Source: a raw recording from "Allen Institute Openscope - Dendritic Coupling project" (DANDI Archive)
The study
Awake head-fixed mice, free to run on a wheel, watched Gabor-patch sequences and natural movies while a dual-beam two-photon mesoscope imaged two depths of visual cortex. Patterns made familiar by habituation were violated in later sessions, to ask whether coupling between apical dendrites and somata depends on how well input matches predictions.

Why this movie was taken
It is one excerpt of many recordings, not chosen for what it shows. Male mouse 690226 (Cux2-CreERT2;Camk2a-tTA;Ai93, 149 days old), posteromedial visual area; layer 2/3 pyramidal neurons express GCaMP6f (brighter when calcium rises). Left: nominal 45 µm, aimed at apical dendrites, may include upper somata. Right: nominal 165 µm, aimed at cell bodies. Planes are simultaneous; contrast is fixed but set separately, and bright cells can ghost at the same spot in the other panel. Forward movies: 'Touch of Evil' 0.8-9.8, 20.8-29.8 and 40.8-49.8 s; 'flower' 10.8-19.8 and 30.8-39.8 s; 1 s blanks between. Recorded running speed is 0 throughout. 160 frames, 0-50.11 s, about 0.32 s apart, each averaging 3 raw frames (9.5 Hz), blurring fast events. Motion-corrected and denoised by the authors; scale not recorded; orientation may be rotated or mirrored.

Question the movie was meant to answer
Does fluorescence change at either depth during familiar forward movies and blanks, where and when, and are any changes related between depths?

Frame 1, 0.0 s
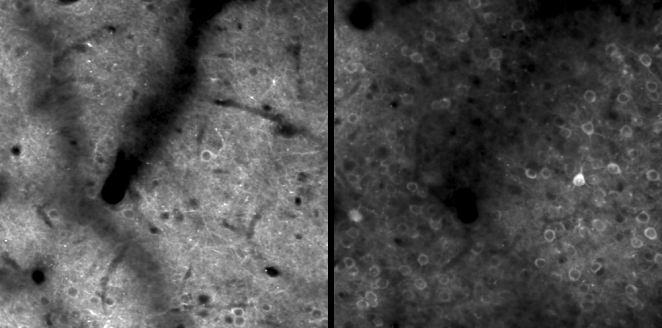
The tissue is upper visual cortex, where layer 2/3 pyramidal cells send apical dendrites up toward layer 1. Basal and perisomatic synapses carry much of the feedforward visual drive, while the tufts receive many long-range feedback inputs. In other work, sodium spikes open voltage-gated calcium channels in the soma and can back-propagate, while NMDA-receptor or calcium events can arise locally in dendrites. GCaMP6f reports either as brightening, so the experiment asks whether the two compartments stay coupled when the input is predictable.

The shallow plane holds a dense felt of fine neurites, with bright puncta, short process segments and a few somata, one bearing a curved, beaded process. The deeper plane holds many cell bodies, mostly rings because the sensor stays out of the nucleus. Two somata are filled and brighter, probably from high calcium or from strong expression with sensor entering the nucleus. Unlabelled vessels are dark; a large one appears to dive through both planes, shading the deeper tissue.

The first movie begins at 0.8 s and the mouse is not running, so this is a pre-movie reference. One frame cannot separate resting brightness from activity, and no tuft can yet be assigned to a soma.

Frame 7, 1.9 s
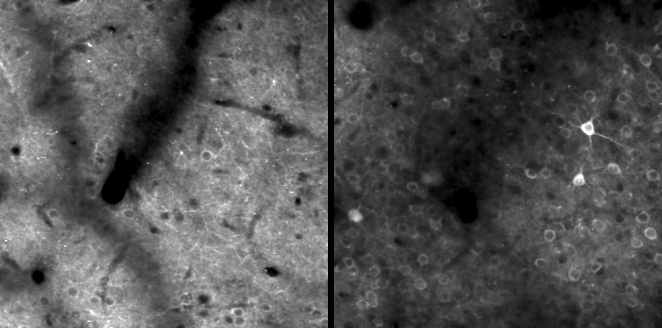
Separate calcium transients pass through sparse neurons while most of the population stays quiet. Between 0.3 and 0.6 s, before the movie starts, a T-shaped shallow branch and scattered puncta on the left side of the field brighten, and the filled soma at that edge of the deep plane brightens with them.

A second pyramidal cell, beside the diving vessel, is recruited in the same moment. A short shallow process, a faint, blurred deep soma offset beneath it and thin neurites around that soma rise together; the neurites and process fade by 1.3 s, the soma more slowly. A spike burst filling one cell's basal dendrites and tuft would explain this. With two cells active at once, the T-shaped branch cannot be assigned to either.

By 1.6 s, after movie onset, a previously dim deep pyramidal cell abruptly lights up its soma and radiating basal dendrites, probably from a spike burst, and stays bright at 1.9 s. A short, curved shallow segment near it brightens at 1.6 s and soon fades; its offset and thread-like shape argue against a simple ghost, but not conclusively. One event cannot establish a visual response.

The curved, beaded shallow process noted earlier also brightens briefly at 0.3-0.6 s and is back to its starting level by 1.9 s.

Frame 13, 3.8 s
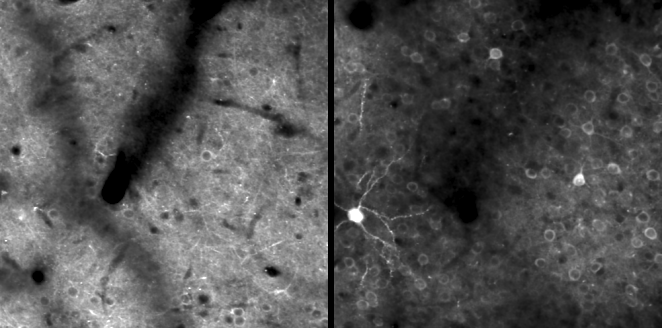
The filled pyramidal cell at the left edge of the deep plane fires again, much more strongly, about 3 s into the movie clip. Its soma and basal dendrites strengthen slightly until 3.5 s, then flare by 3.8 s to reveal many branches, probably because a spike burst drives calcium throughout the arbor. A few shallow puncta and segments roughly above it brighten together with it, a second coincidence that modestly supports a shared cell.

Other activity remains sparse. The deep cell that fired at 1.6 s is largely dim by 2.5 s, consistent with calcium clearance and GCaMP6f decay. A different deep soma peaks around 3.2-3.5 s, and a neighbour brightens briefly at 3.5 s.

A branched shallow process flares at 3.5 s and largely fades by 3.8 s, with no obvious deep partner. This could be a local dendritic event, or its soma may lie outside the imaged planes. Stimulus locking needs repeats.

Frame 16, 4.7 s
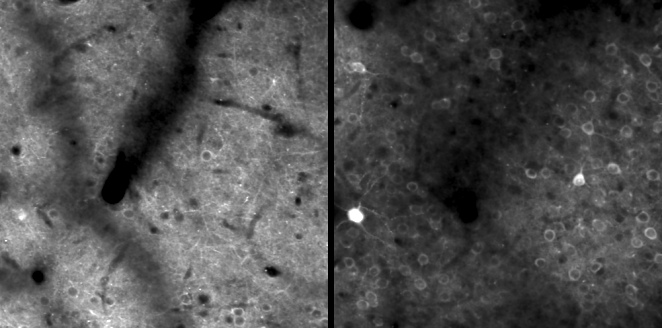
The strongly active pyramidal cell at the left edge is now clearing calcium, and its compartments recover at different speeds. Its basal dendrites stay lit through 4.1 s, drop sharply by 4.4 s and are faint at 4.7 s, while its soma remains near saturation. Thin dendrites have more membrane per volume, so pumps and exchangers probably empty them faster; saturation could also hide a somatic decline, and continued firing cannot be excluded.

The shallow segments near it fade over the same period, again consistent with a shared cell. A rounded spot that persists in the shallow plane exactly over this soma is probably a ghost, so it should not count as coupling.

A second deep pyramidal cell, farther along the same edge, switches on by 4.4 s and still shows a bright soma and short proximal dendrites at 4.7 s, probably from new spikes. The beaded process beside it was lit earlier and is already fading, so it probably belongs to another arbor. No matching shallow event is clear.

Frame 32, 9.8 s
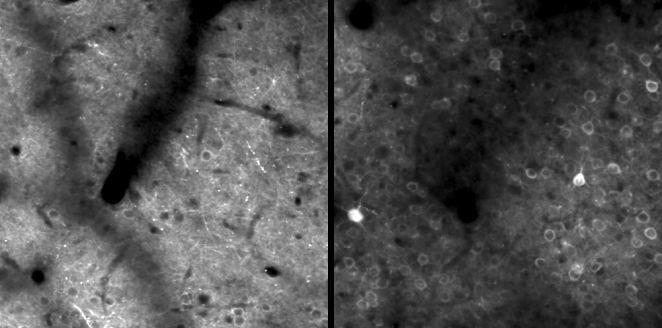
A new burst of sparse activity recruits both depths at the end of the first movie clip. By 9.8 s the pyramidal cell at the left edge has brightened again and its basal dendrites reappear, while several separate deep somata are brighter than at 8.8 s. Shallow beaded processes and scattered puncta light up too, so spiking cells and upper neurites are active in the same window. Their one-to-one links are unknown; shared input, or axons from other cells, could produce this without coupling within one cell.

Before this, the left-edge cell's dendrites refilled modestly at 5.0-5.4 s, so it probably fired again, which helps explain why its soma stayed saturated until about 6 s. The soma then dimmed slowly until 9.5 s, much more slowly than GCaMP6f decay after a few spikes, so a large calcium load or tapering firing is likely. The ghost over it faded as well.

Shallow processes also flared alone at 5.4-5.7 and 8.2-8.5 s, each largely gone within about 0.6 s of its peak, with no clear deep partner. Some activity seen at 9.8 s, including a beaded shallow process and one deep soma, was already rising by 9.5 s, so it is not evidence of an offset response.

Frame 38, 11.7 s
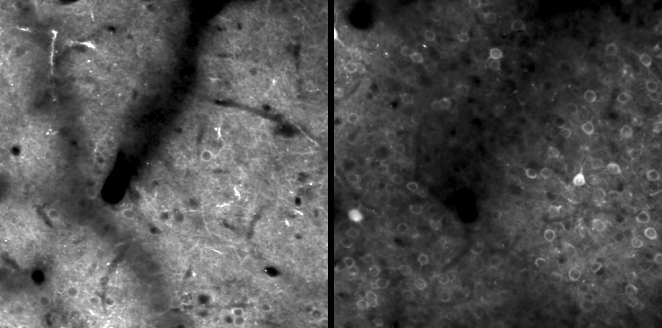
Upper neurites are now recruited in successive groups around the start of the second movie clip, while deep activity stays sparse. A branched, T-shaped shallow process rises by 10.4 s, during the blank, peaks at 10.7 s and again at 11.7 s, so calcium enters at least twice. A nearby deep soma brightens first, at 10.1-10.4 s, but fades while the process persists, so their link is uncertain. Puncta directly beneath one branch are probably ghosts.

A curved shallow process and a deep pyramidal soma laterally offset from it brighten at 10.7 s, peak together at 11.0 s and fade by 11.7 s. This fits spikes invading a connected dendrite, without proving it.

Several short, tortuous shallow segments then light together at 11.3-11.7 s, possibly branches of one tuft. In the deep plane, a blurred soma below and to one side of them and long, thin neurites around it rise weakly in the same window. This could be one cell's soma, basal dendrites and tuft, though the deep rise is small.

The tortuous group follows movie onset by about half a second; the 30.8 s repeat can test a visual response. The left-edge cell is clearing calcium again, its dendrites ahead of its soma.

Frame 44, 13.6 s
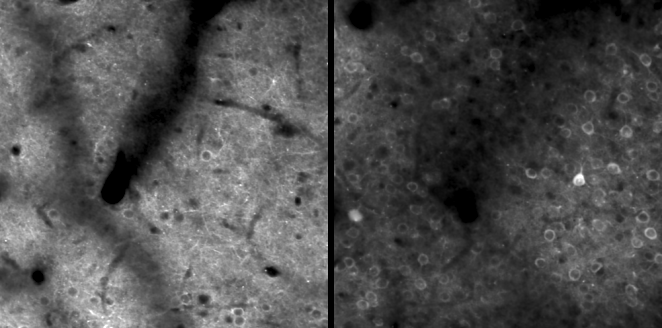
The pyramidal cell beside the diving vessel probably fires again, the best case so far for whole-arbor activation. By 12.3 s its shallow process and the thin deep neurites start to brighten; at 12.6 s they peak while the faint soma, slightly offset beneath the process, also lights. This is the same set that rose at 0.6 s. The process and neurites are nearly clear by 13.2 s, whereas the soma peaks at 12.9 s and is still fading at 13.6 s, as expected if thin dendrites empty faster. A spike burst filling basal dendrites and tuft would explain this, and the neurites' spread argues against a ghost. Vessel shading probably makes the soma look weaker than it is, and no continuous trunk is visible, so several coactive cells remain possible.

The earlier shallow groups clear calcium: the tortuous segments fade sharply by 12.0 s, the branched process more gradually through 12.6 s. A deep cell cut off by the field's edge fades along with the branched process, making it another possible partner.

By 13.6 s both planes are mostly quiet, though the movie continues, and the filled left-edge soma is still slowly dimming. The 30.8 s repeat can test this burst around 32.3-32.9 s.

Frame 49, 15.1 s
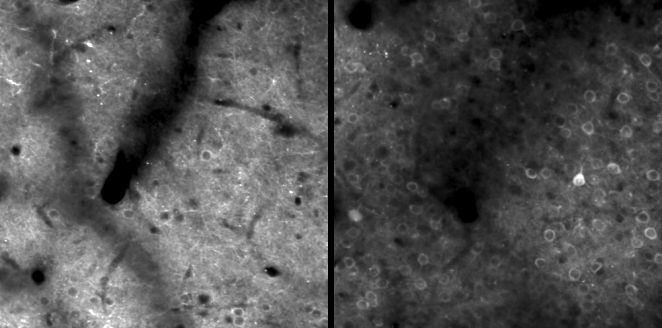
The shallow layer is now recruiting a scattered set of neurites on the left side of the field, about 3.7 s into the second movie clip. Segments near the left edge brighten faintly by 14.5 s, more by 14.8 s and most at 15.1 s, joined by a long process and many puncta. GCaMP6f rises faster than this for a single brief event, so calcium entry is probably repeated or sustained, in one spreading tuft or several coactive cells or axons.

The filled left-edge soma keeps dimming meanwhile, so it does not drive this group. This side of the field also lit at 0.6 s, but the main segments were silent then; only the T-shaped branch is shared, more weakly now. They are therefore mostly a different set of neurites. Small deep puncta appear under the active region at 15.1 s and could be neurites or partly ghosts.

Separately, a deep pyramidal soma on the far side brightens abruptly at 14.2 s and largely fades by 15.1 s, probably after a short spike burst, with no clear shallow partner. The repeat can test both events around 34.2-35.1 s.

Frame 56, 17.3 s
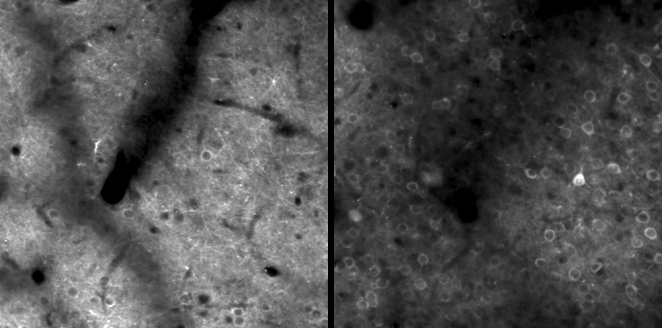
The pyramidal cell beside the diving vessel probably fires again, strengthening the case for whole-arbor activation. Between 16.7 and 17.0 s, the shallow process beside the vessel, the faint soma offset beneath it and thin, beaded processes around that soma all light together, apparently the same set as at 12.6 s. Repeated joint recruitment makes chance coactivity less likely, though shared input to several cells remains possible. By 17.3 s the soma is still bright while the beaded processes start to fade, consistent with faster calcium clearance in thin dendrites.

The scattered left-side neurites decay from 15.4 s and are mostly dim by 16.4 s. As they do, a diffuse rise of about 10% spreads over that side at both depths, peaks at 16.1 s and subsides by 16.7 s. This is probably unresolved activity in many fine neurites, since no single cell accounts for it. The deep puncta fade alongside the shallow neurites, so ghosting remains possible.

Elsewhere, a beaded shallow process flares at 16.7 s and is nearly gone by 17.3 s without a clear deep partner, suggesting a local dendritic event, an axon or an unimaged soma. The second clip's repeat can test these events around 36.7-37.3 s.

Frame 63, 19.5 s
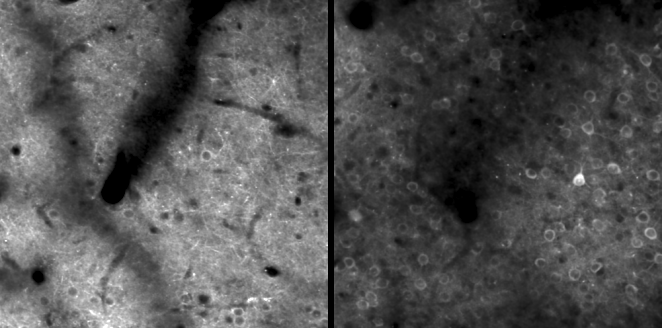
The pyramidal cell beside the diving vessel clears its calcium in the same order as before. Its shallow process drops sharply by 17.6 s, while the soma is still lit then, faint at 18.0 s and nearly gone by 18.3 s. Thin, beaded neurites that pass near the left-edge soma, lit at 17.0-17.3 s, also fade while that soma barely changes. They lit with the vessel-side cell at 0.6 and 12.6 s as well, so they are probably its basal dendrites.

As this event decays, a neighbouring deep soma brightens at 17.6 s and peaks at 18.0 s, together with a curved shallow process well offset from it. The offset argues against a ghost, but the process is still lit at 18.3 s when the soma has dimmed. It also runs close to a shallow soma, which could be its real owner, so coupling is only weakly supported.

A compact shallow spot lights from 17.6 to 18.3 s without a clear deep partner. A deep soma near the brightest filled cell brightens at 18.9-19.2 s and fades by 19.5 s, probably a short burst. The repeat can test these events around 37.6-39.2 s.

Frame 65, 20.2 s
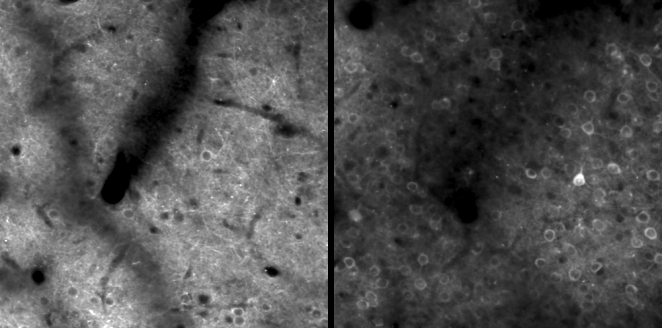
Upper neurites clear calcium as the second movie clip ends, and the start of the blank brings no broad offset response at either depth. A cluster of bright, tortuous shallow segments near the group of upper somata is lit at 19.5 s, weaker at 19.9 s and largely gone by 20.2 s, so its calcium entry probably stopped before or near the clip's end at 19.8 s. No clear deep partner fades with it, leaving a local dendritic event, an axon or an unimaged soma possible.

One far-side deep pyramidal soma does the opposite. It begins to rise as the clip ends, is clearly brighter by 19.9 s and roughly doubles its signal by 20.2 s. It could be answering the disappearance of the image or the clip's last frames. It stayed near baseline at 9.8-10.1 s, so it is not a fixed response to every clip's end.

By 20.2 s, a short shallow segment beyond the diving vessel also brightens, too small and isolated to suggest whole-arbor activation. Most deep somata hold steady. This single blank argues against a strong, synchronous offset response, but leaves room for sparse ones.

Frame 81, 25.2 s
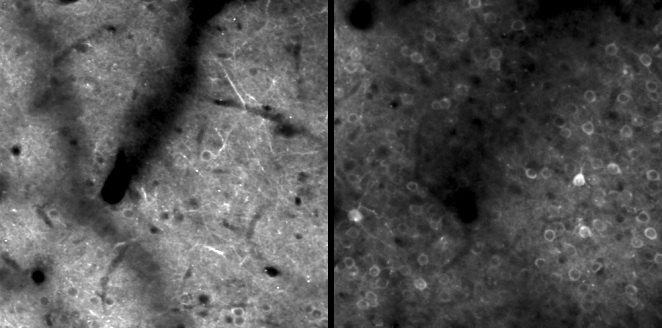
Visual drive now shows itself, because neurons repeat what they did in the first showing of this clip. At 21.1-21.4 s a curved shallow process lights, and a deep pyramidal cell with radiating dendrites follows at 21.4-21.7 s; the same two lit at 1.6-1.9 s, so both recur 0.3-1.1 s into the clip. The deep soma that peaked at 3.5 s peaks again at 23.3 s, and the thick branched shallow process that flared at 3.5 s returns at 23.3-23.6 s, again 2.5-2.8 s in. In other work, visual cortical cells respond to repeated movies with sparse episodes stable in time [PMC8397750].

Other dendrites are not tied to the image. At 22.4-22.7 s the T-shaped branch, lit earlier at 0.6 and 11.7 s, and several thick processes across the vessel flare, and most have faded by 23.6 s. The brightness across whole branch points suggests large calcium entry, from back-propagating bursts or dendritic events. No deep soma clearly matches them, and puncta beneath the T-shaped branch may be ghosts.

By 25.2 s, the left-edge pyramidal cell fires again, refilling its soma and basal dendrites 4.4 s into the clip. It had flared 3.0 s into the first showing, so its timing is loose at best.

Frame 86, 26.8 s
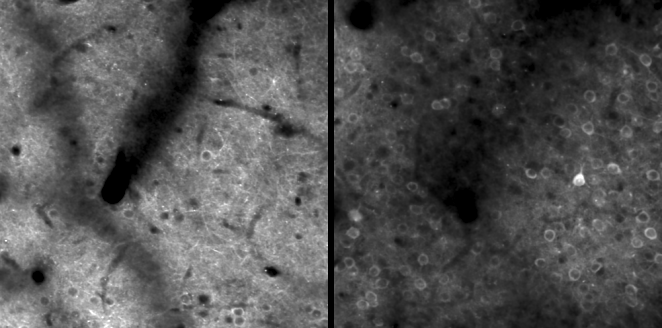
Several shallow neurites reach peak calcium together, then clear, while firing moves to other deep pyramidal cells. The curved process, a segment beside the diving vessel and two thicker segments peak at 25.5 s and largely fade by 26.2-26.5 s. The shallow soma beside the curved process barely changes, so its ownership of that process remains unproven. A compact deep spot near one thicker segment is also bright at 25.2-25.5 s but gone by 25.8 s, before that segment fades. Coupling is possible, but so is a nearby, separately active neurite.

The left-edge cell loses its dendritic signal first, and its soma dims clearly by 25.8 s. This recovery is faster than after its earlier flare, suggesting a smaller calcium load this time.

A deep soma across the vessel rises at 25.8 s, peaks at 26.2 s and fades by 26.8 s, probably after a short burst, without a clear shallow partner. By 26.8 s, a soma neighbouring the left-edge cell has brightened as that cell declines, so nearby cells fire at different times.

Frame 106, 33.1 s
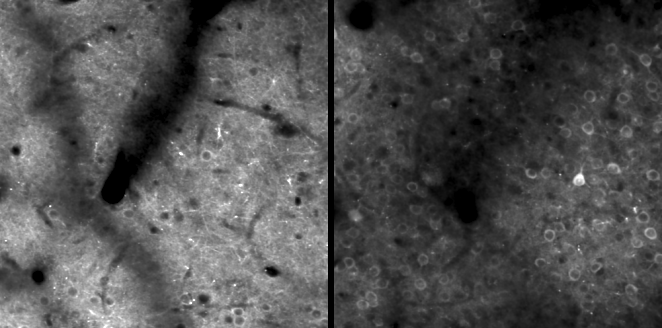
Neurons at both depths keep replaying the earlier showings, through the end of the first clip and into the second clip's repeat. A forked shallow branch flares at 28.0-28.4 s as it did at 8.2-8.5 s, and a long beaded process lights by 29.0 s as at 9.5 s. A deep soma rises at 29.3-29.6 s, again close to its earlier time. With the same image sequence as the common factor, visual drive is the likely cause.

The blank starting at 29.8 s brings sparse deep activity: the far-side soma that rose at 19.9 s rises again at 29.9 s. A thick shallow segment lights with it and peaks at 30.3-30.6 s, before the next clip.

The second clip then tests earlier predictions. The tortuous segments of 11.3 s fail to return, and the T-shaped branch returns only weakly at 31.5 s. However, a deep soma peaks at 31.8 s and an edge cell at 32.1 s, as at 11.7 and 12.0 s. The cell beside the diving vessel also fires on time: its shallow process, faint soma and deep neurites light at 32.5-32.8 s, inside the predicted 32.3-32.9 s, and the soma is still fading at 33.1 s while the process has cleared. This favours stimulus-related recruitment of that burst.

By 33.1 s scattered shallow puncta and deep beaded neurites are also lit.

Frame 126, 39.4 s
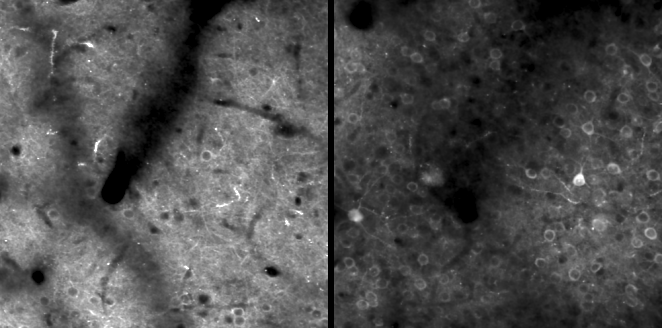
The second clip's repeat recruits many of the same neurites, while two apparent whole cells fire on their own schedule. The left-side shallow segments expected around 35.1 s do return, rising at 34.7 s and peaking at 35.0 s with much the same shape and timing. The far-side soma of 14.2 s does not, so responses repeat only in part.

The pyramidal cell beside the diving vessel fires at 36.2 s, about 0.7 s before its predicted window. Its deep neurites and soma light clearly but its shallow process rises little, so spikes may invade the tuft variably. At 39.1-39.4 s soma, neurites and process all light strongly, although the cell was quiet at the matching 19.5 s. Its firing is therefore only partly tied to the movie.

Deep cells take turns elsewhere: one far-side soma at 34.0 s, another cell at 35.0 s, then the brightest filled cell at 36.2 s with its proximal dendrites. The left-edge cell refills at 37.8 s, dendrites included, and has dimmed by 38.8 s.

At 39.1 s the tortuous shallow segments flare again, with the blurred deep soma and long neurites that rose with them at 11.7 s. This repeated grouping, like the vessel-side cell's, supports coupling within one arbor. The T-shaped branch lights too, so shared input or state could recruit several cells.

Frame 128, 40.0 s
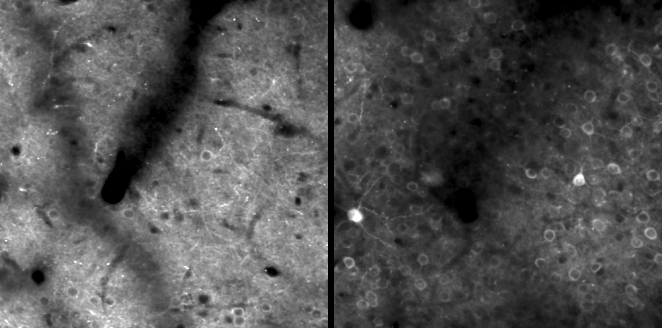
The pyramidal cell at the left edge fires again, just as most of the upper neurites are clearing calcium. Its basal dendrites strengthen along their length by 39.7 s and have begun to dim by 40.0 s, while its soma keeps brightening. This fits a spike burst filling the arbor, with thin dendrites peaking and emptying sooner than the larger soma. The rise starts by the time the clip ends at 39.8 s, so it is unlikely to be an offset response, and the same cell barely changed at the end of the first showing.

The shallow branches lit at 39.4 s fade sharply by 39.7 s, opposite to this soma, so they are unlikely to be its tuft; no clear shallow partner rises with it. The process beside the diving vessel and its beaded deep neurites fade ahead of their faint soma, as in earlier bursts.

The far-side deep soma that rose at 19.9 and 29.9 s rises again at 40.0 s, just after the image disappears. Three of four clip endings now fit, so this cell is a candidate for a genuine offset or late-clip response. A ring-shaped soma below the left-edge cell brightens strongly at 40.0 s, having done so only weakly at 20.2 s. Two cells do not make a population offset response.

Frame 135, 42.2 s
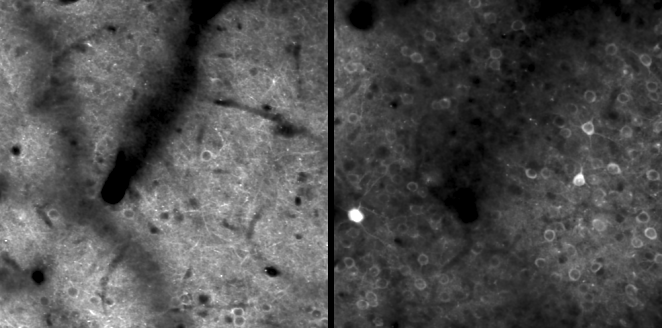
The network now recruits many cells and neurites at both depths together during the blank, in one of the broadest events so far. By 40.3 s, tortuous shallow segments, other upper branches, puncta and several deep beaded neurites light; most persist or strengthen at 40.7 s and fade by 41.0 s. The left-edge cell also fires again, so the dendritic dimming at 40.0 s was only a pause between bursts. Its basal dendrites are nearly cleared by 42.2 s, while its soma stays near saturation. The round shallow spot over it is probably its ghost.

The blurred deep soma and the long neurites around it fire with the tortuous segments for the third clear time, after 11.7 and 39.1 s, here most strongly. The soma stays lit after the segments fade, and it leaves little trace in the shallow plane above it, so ghosting cannot explain the set. One cell's basal dendrites, soma and tuft is the simplest reading, though no trunk is seen.

This event peaks before the movie starts at 40.8 s. It could be an offset response, but earlier blanks showed none this broad, so a brief shift in internal state seems likelier.

At 41.3-41.6 s a curved shallow process lights, and the deep pyramidal cell with radiating dendrites follows at 41.6-41.9 s. Both did so after 0.8 and 20.8 s, so this is a visual response in all three showings.

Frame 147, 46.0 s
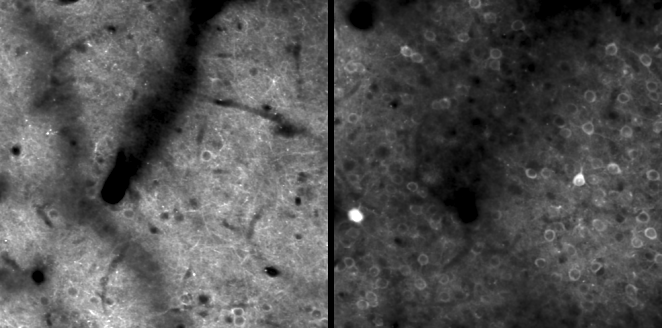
The pyramidal cell at the left edge fires again, about 4 s into the first clip's third showing. Its soma dims until 44.4 s, rises at 44.8 s and saturates at 45.1 s as its basal dendrites refill; by 46.0 s those dendrites have faded while the soma stays near saturation. Flares fell about 3.0, 4.4 and 4.3 s into the three showings, so a loose visual preference is possible, although the cell also fires at other times.

A beaded deep neurite well away from this soma lights with it at 45.1-45.4 s and clears by 46.0 s. It has done so in its stronger earlier bursts too, so it is probably a distant branch of the same cell, although another cell sharing its drive cannot be excluded.

A different deep soma shows what tight locking looks like. It flares at 43.2-43.5 s and largely clears by 44.1 s, 2.4-2.7 s into the clip; in the two earlier showings it peaked at 3.5 and 23.3 s, at almost the same moment.

Elsewhere, one of a touching pair of deep somata brightens only at 46.0 s. A shallow segment at 42.9 s and a cluster of puncta at 46.0 s have no clear deep partners.

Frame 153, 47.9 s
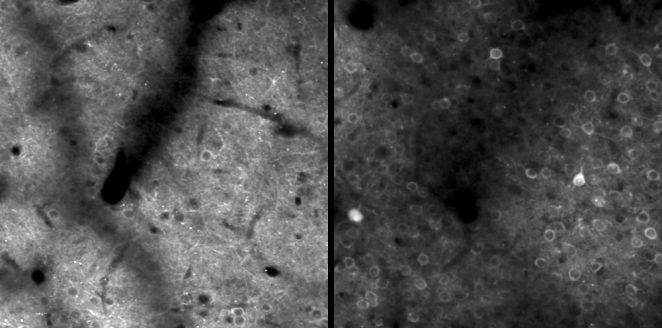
The left-edge pyramidal cell now clears its calcium without an obvious new burst, while a different deep cell takes over firing. The left-edge soma drops out of saturation slowly between 46.6 and 47.9 s, long after its basal dendrites faded, again suggesting a large somatic calcium load or tapering spikes. The bright member of the touching pair recovers by 46.6 s, consistent with a shorter burst.

A thin, straight shallow process lights at 46.3-46.6 s and is nearly gone by 47.0 s. The touching pair lies to one side of it in the deep plane, but that soma is already fading as the process peaks, so coupling is only weakly supported.

A deep spot and fine thread brighten at 46.6-47.0 s, then fade before a nearby ring-shaped soma flares at 47.6 s and stays bright. That order argues against one shared burst. This ring-shaped soma is the cell that flared at 43.2 s. It also fired at 7.6 s, the same 6.8 s into the first showing, but not at 27.6 s, so its second response repeats unreliably. A short shallow segment beside the vessel lights at 47.6 s, well offset from this soma and dimmer by 47.9 s, so the link remains uncertain.

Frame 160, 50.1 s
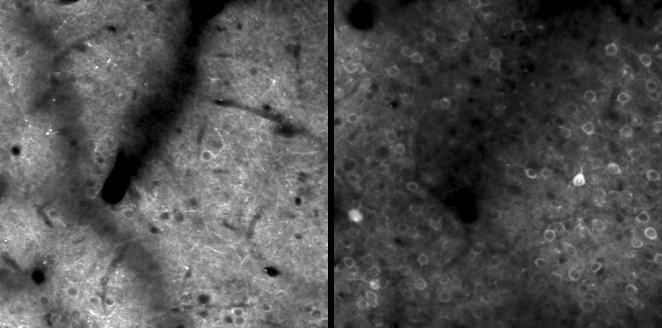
Upper branches replay the clip once more, and a far-side deep pyramidal cell fires a strong, brief burst beside them. That soma flares by 48.2 s, peaks with a thin dendrite at 48.5 s and has largely cleared by 49.2 s. A forked shallow branch almost above it brightens and fades over the same frames, which by itself looks like coupling. However, the fork also flared at 8.2-8.5 and 28.0-28.4 s, at nearly the same point in the clip, while this soma stayed silent, and the soma fired at 14.2 s without the fork. The fork is therefore probably another cell's dendrite driven by the image, and its overlap with this burst is likely coincidence or shared input. Several separated shallow branches light with it, as before.

The ring-shaped soma from 47.6 s clears by about 48.2 s, and the left-edge soma keeps dimming until 49.8 s. A beaded shallow process lights at 49.2-49.5 s without a clear deep partner.

As the blank begins, only a few shallow puncta and a few deep somata brighten, including one below the left-edge cell, again showing no broad offset response. Across the movie, activity is sparse at both depths. Many somata and branches repeat with the image, while the best-coupled cells fire largely on their own schedule.

